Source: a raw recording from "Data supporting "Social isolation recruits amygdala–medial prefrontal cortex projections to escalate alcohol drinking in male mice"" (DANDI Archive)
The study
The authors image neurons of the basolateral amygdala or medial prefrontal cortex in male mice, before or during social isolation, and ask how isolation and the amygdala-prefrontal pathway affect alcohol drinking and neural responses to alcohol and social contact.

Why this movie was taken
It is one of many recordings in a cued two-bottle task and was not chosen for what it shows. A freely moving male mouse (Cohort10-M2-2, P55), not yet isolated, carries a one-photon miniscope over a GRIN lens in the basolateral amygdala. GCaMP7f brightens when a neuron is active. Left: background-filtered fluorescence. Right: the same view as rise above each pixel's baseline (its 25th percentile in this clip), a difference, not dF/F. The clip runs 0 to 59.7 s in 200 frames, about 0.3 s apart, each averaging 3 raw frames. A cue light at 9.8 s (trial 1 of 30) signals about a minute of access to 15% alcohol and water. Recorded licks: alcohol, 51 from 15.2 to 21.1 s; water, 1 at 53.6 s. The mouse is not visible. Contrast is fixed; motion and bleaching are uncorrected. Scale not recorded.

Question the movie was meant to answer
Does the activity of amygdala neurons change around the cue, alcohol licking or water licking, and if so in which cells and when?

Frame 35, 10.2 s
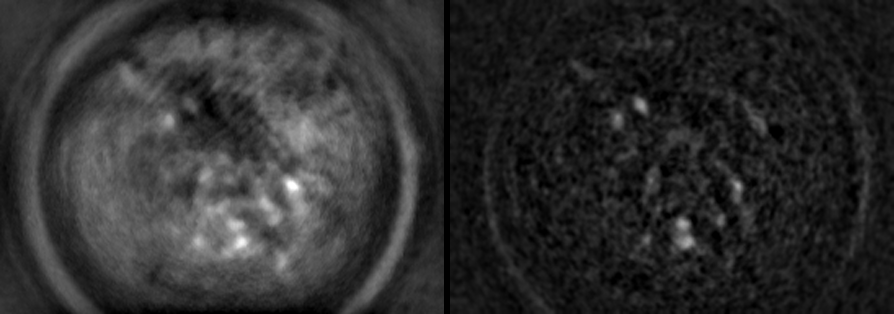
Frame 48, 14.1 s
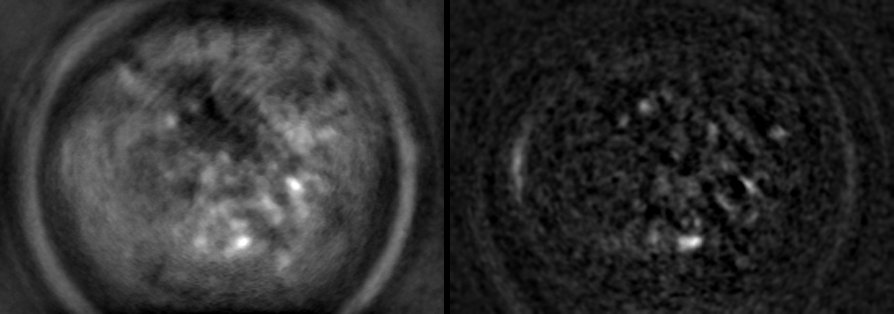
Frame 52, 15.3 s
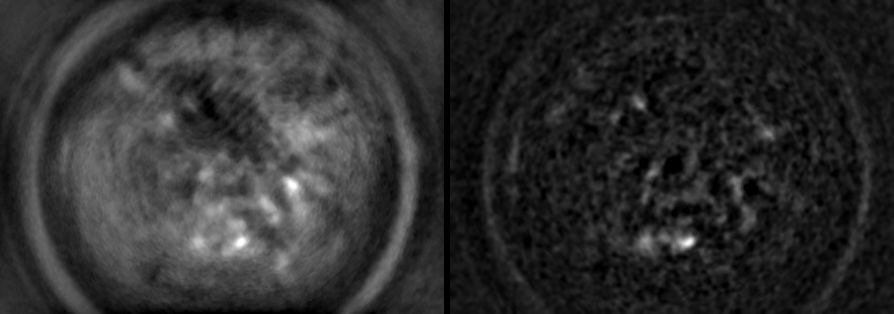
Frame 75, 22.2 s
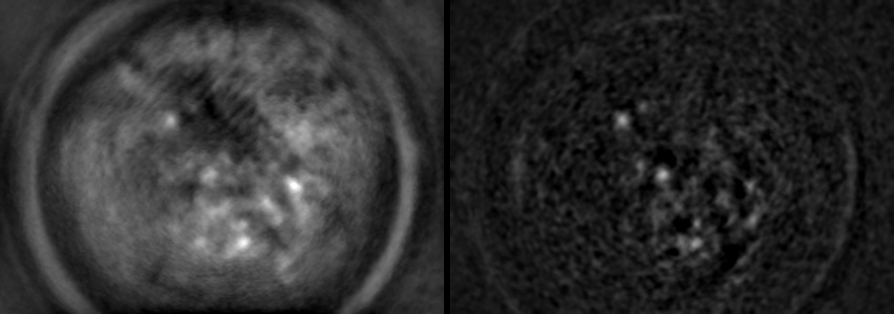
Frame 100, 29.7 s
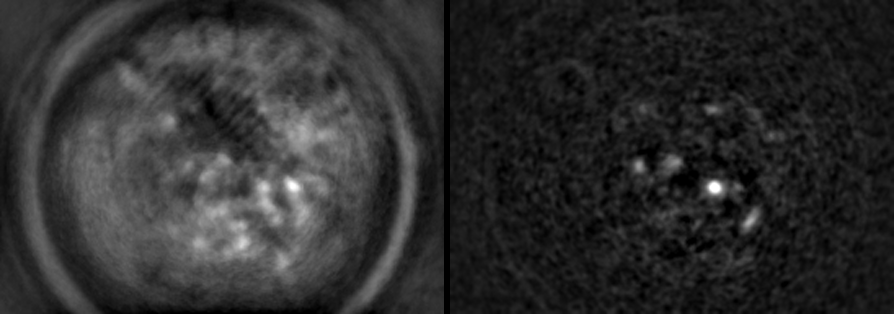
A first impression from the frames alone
A site falls below baseline throughout alcohol licking, then rises about 3.5-4.5 s after the bout. Seen: in every sampled frame from 15.3 to 20.4 s (licking runs 15.2-21.1 s) a distinct dark hole sits at nearly the same place, and it lingers nearby at 21.9-23.7 s. By 25.5-27.0 s the broad patch brightens at that same place. The hole is absent in steadier pre-cue frames such as 3.3, 5.1 and 6.6 s. The notes looked only for rises during licking and did not report this. Inference: cells with tonic activity may be inhibited while the mouse drinks and released or rebound afterwards. Alternatives are a sustained tissue offset from the posture at the spout (a weaker dark area is also there in the displaced 9.3 s frame), a vascular absorption change beside the dark band, or the baseline definition, since a quarter of frames must lie below it at each pixel.

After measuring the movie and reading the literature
One amygdala spot dims during one alcohol bout
In the single alcohol-drinking bout recorded, one cell-sized spot in a mouse's amygdala dimmed about 0.7 s before the first lick, stayed dim until the last lick, then recovered partly and brightened about three seconds later, but whether drinking caused this could not be tested.

One spot in the basolateral amygdala dims around the one alcohol bout in this clip. Whether drinking causes it is untested: no other trial, reference fluorophore or posture record was available, and 0 of 4 other movies has a comparable bout.

The dimming is in the unsubtracted panel. The spot reads 96.9 before, 87.0 during and 92.5 after licking, and its 20 lowest frames of 200 all lie at 15.3-21.3 s. It starts near 14.5 s, before the first lick. Recovery begins as licking ends but is incomplete, from 0 to 87% depending on the exact pixels.

Sideways movement alone does not explain the depth. Twenty of 20 pre-lick frames with matching displacement are 5.4 to 16.3 units brighter, and 14 other large head movements changed the spot by -4.1 to +6.9. A local shift, stretch, blur and gain model leaves two thirds of the onset drop, as one blob. Control spots change by at most 0.7 unit. The recovery step is weaker: 3.1 units survive against a residual SD of 3.0.

Several measurements count against a specific response. The onset coincides with a large movement. Six of 29 active sites are low in the lick window, as in only 5% of windows, so a shared tilt or focus change, or a shared neural change, is possible. Dips of this depth occur at some site in 38% of window positions, and this one is seventh of 29. Sharpness varies between epochs and does not exclude a focus change.

The best reading is a local fall in calcium signal, about 55%. Tonic firing, inhibition and a drinking-state signal are inference. Release or rebound is not supported: the spot stays partly low for about 2.4 s, then brightens from 24.3 s, and a similar rise at 43-47 s follows only a shallower trough above baseline. Some of the later apparent hole is contrast with a neighbouring spot at (213,173) that brightens.

The subtraction, averaging and excerpt did not create the dip, but one trial of 30 can make chance look like locking. The authors, in PMC13633117, kept negative transients and clustered BLA alcohol responses; figures were not viewable. Inhibition during alcohol consumption is reported for central amygdala units. What is left as new is one site's time course in one bout.

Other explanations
(a) In-plane motion, ~10%: for, posture step at onset and uncorrected local shift of ~0.5 px (y) versus 10-14 s and ~0.9 px versus 22-24 s; against, image slope ~2 units/px gives ~1-2 units, and 20/20 matched frames lack the depth, although two frames after the 9.3 s jerk (9.6, 9.9 s) show about 40% of it. (b) Out-of-plane shift held by spout posture, ~20%: for, flat plateau, sites low together (6 of 29), uneven recovery; against, 2 sites rise and controls are steady. Sharpness does not decide: licking 1.755 equals 10-14 s 1.761, but other epochs are 1.70-1.72. (c) Neighbour crosstalk or band-pass ringing, ~8%: near neighbours change -3.7 to +1.4; regression predicts 93.7, observed 87.0, with weak R2 0.29. (d) Vascular/absorption change, ~5%: dark band steady at 36.6, 37.2, 36.8. (e) Percentile baseline or excerpting: cannot make the dip, which is in the unsubtracted panel; 3-frame averaging (0.3 s) cannot make a 6 s plateau. Choosing one trial of 30 can make a coincidence look locked.

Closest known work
Nearest: PMC13633117 (opened, passages): same dataset and task, keeps decreases and clusters BLA alcohol responses; differs in averaging bouts. New at most: the time course of one site in one bout. PMC11033178 (opened, passages): rat central amygdala units excited or inhibited around port entry and alcohol licking; different nucleus, electrodes. PMC10984017 (opened, passages): preprint; inhibition to alcohol stated for mPFC. PMC11316773 (opened, passages): BLA Etv1 cells peak away from food, not alcohol. PMC10942609 (opened, passages): BLA units suppressed by cholinergic photostimulation in a licking task. PMC7529459 (opened, passages): bulk BLA CaMKII signal rises at reward retrieval, the opposite sign. PMC13483781 (opened; front matter only).

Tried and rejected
Registration, matched frames, motion regression (pre-lick R2 0.46 predicts 96.2, observed 87.0; all non-lick frames R2 only 0.12), local fit and neighbour regression do not remove the dip. Field scan, best dip-versus-noise score: exceeded elsewhere in 79%, 19% and 32% of windows for lengths of 16, 20 and 24 frames; by depth 95%, 63% and 60%; at the site itself the lick window is at the 94th-99th percentile. Other falls of similar speed occur at the site (-9.9 at 54.0 s, -9.0 at 47.7 s). Corrected from my first version: 'recovered within a second' (only 0-87%), 'sharpness steady', and the single favourable 19%.

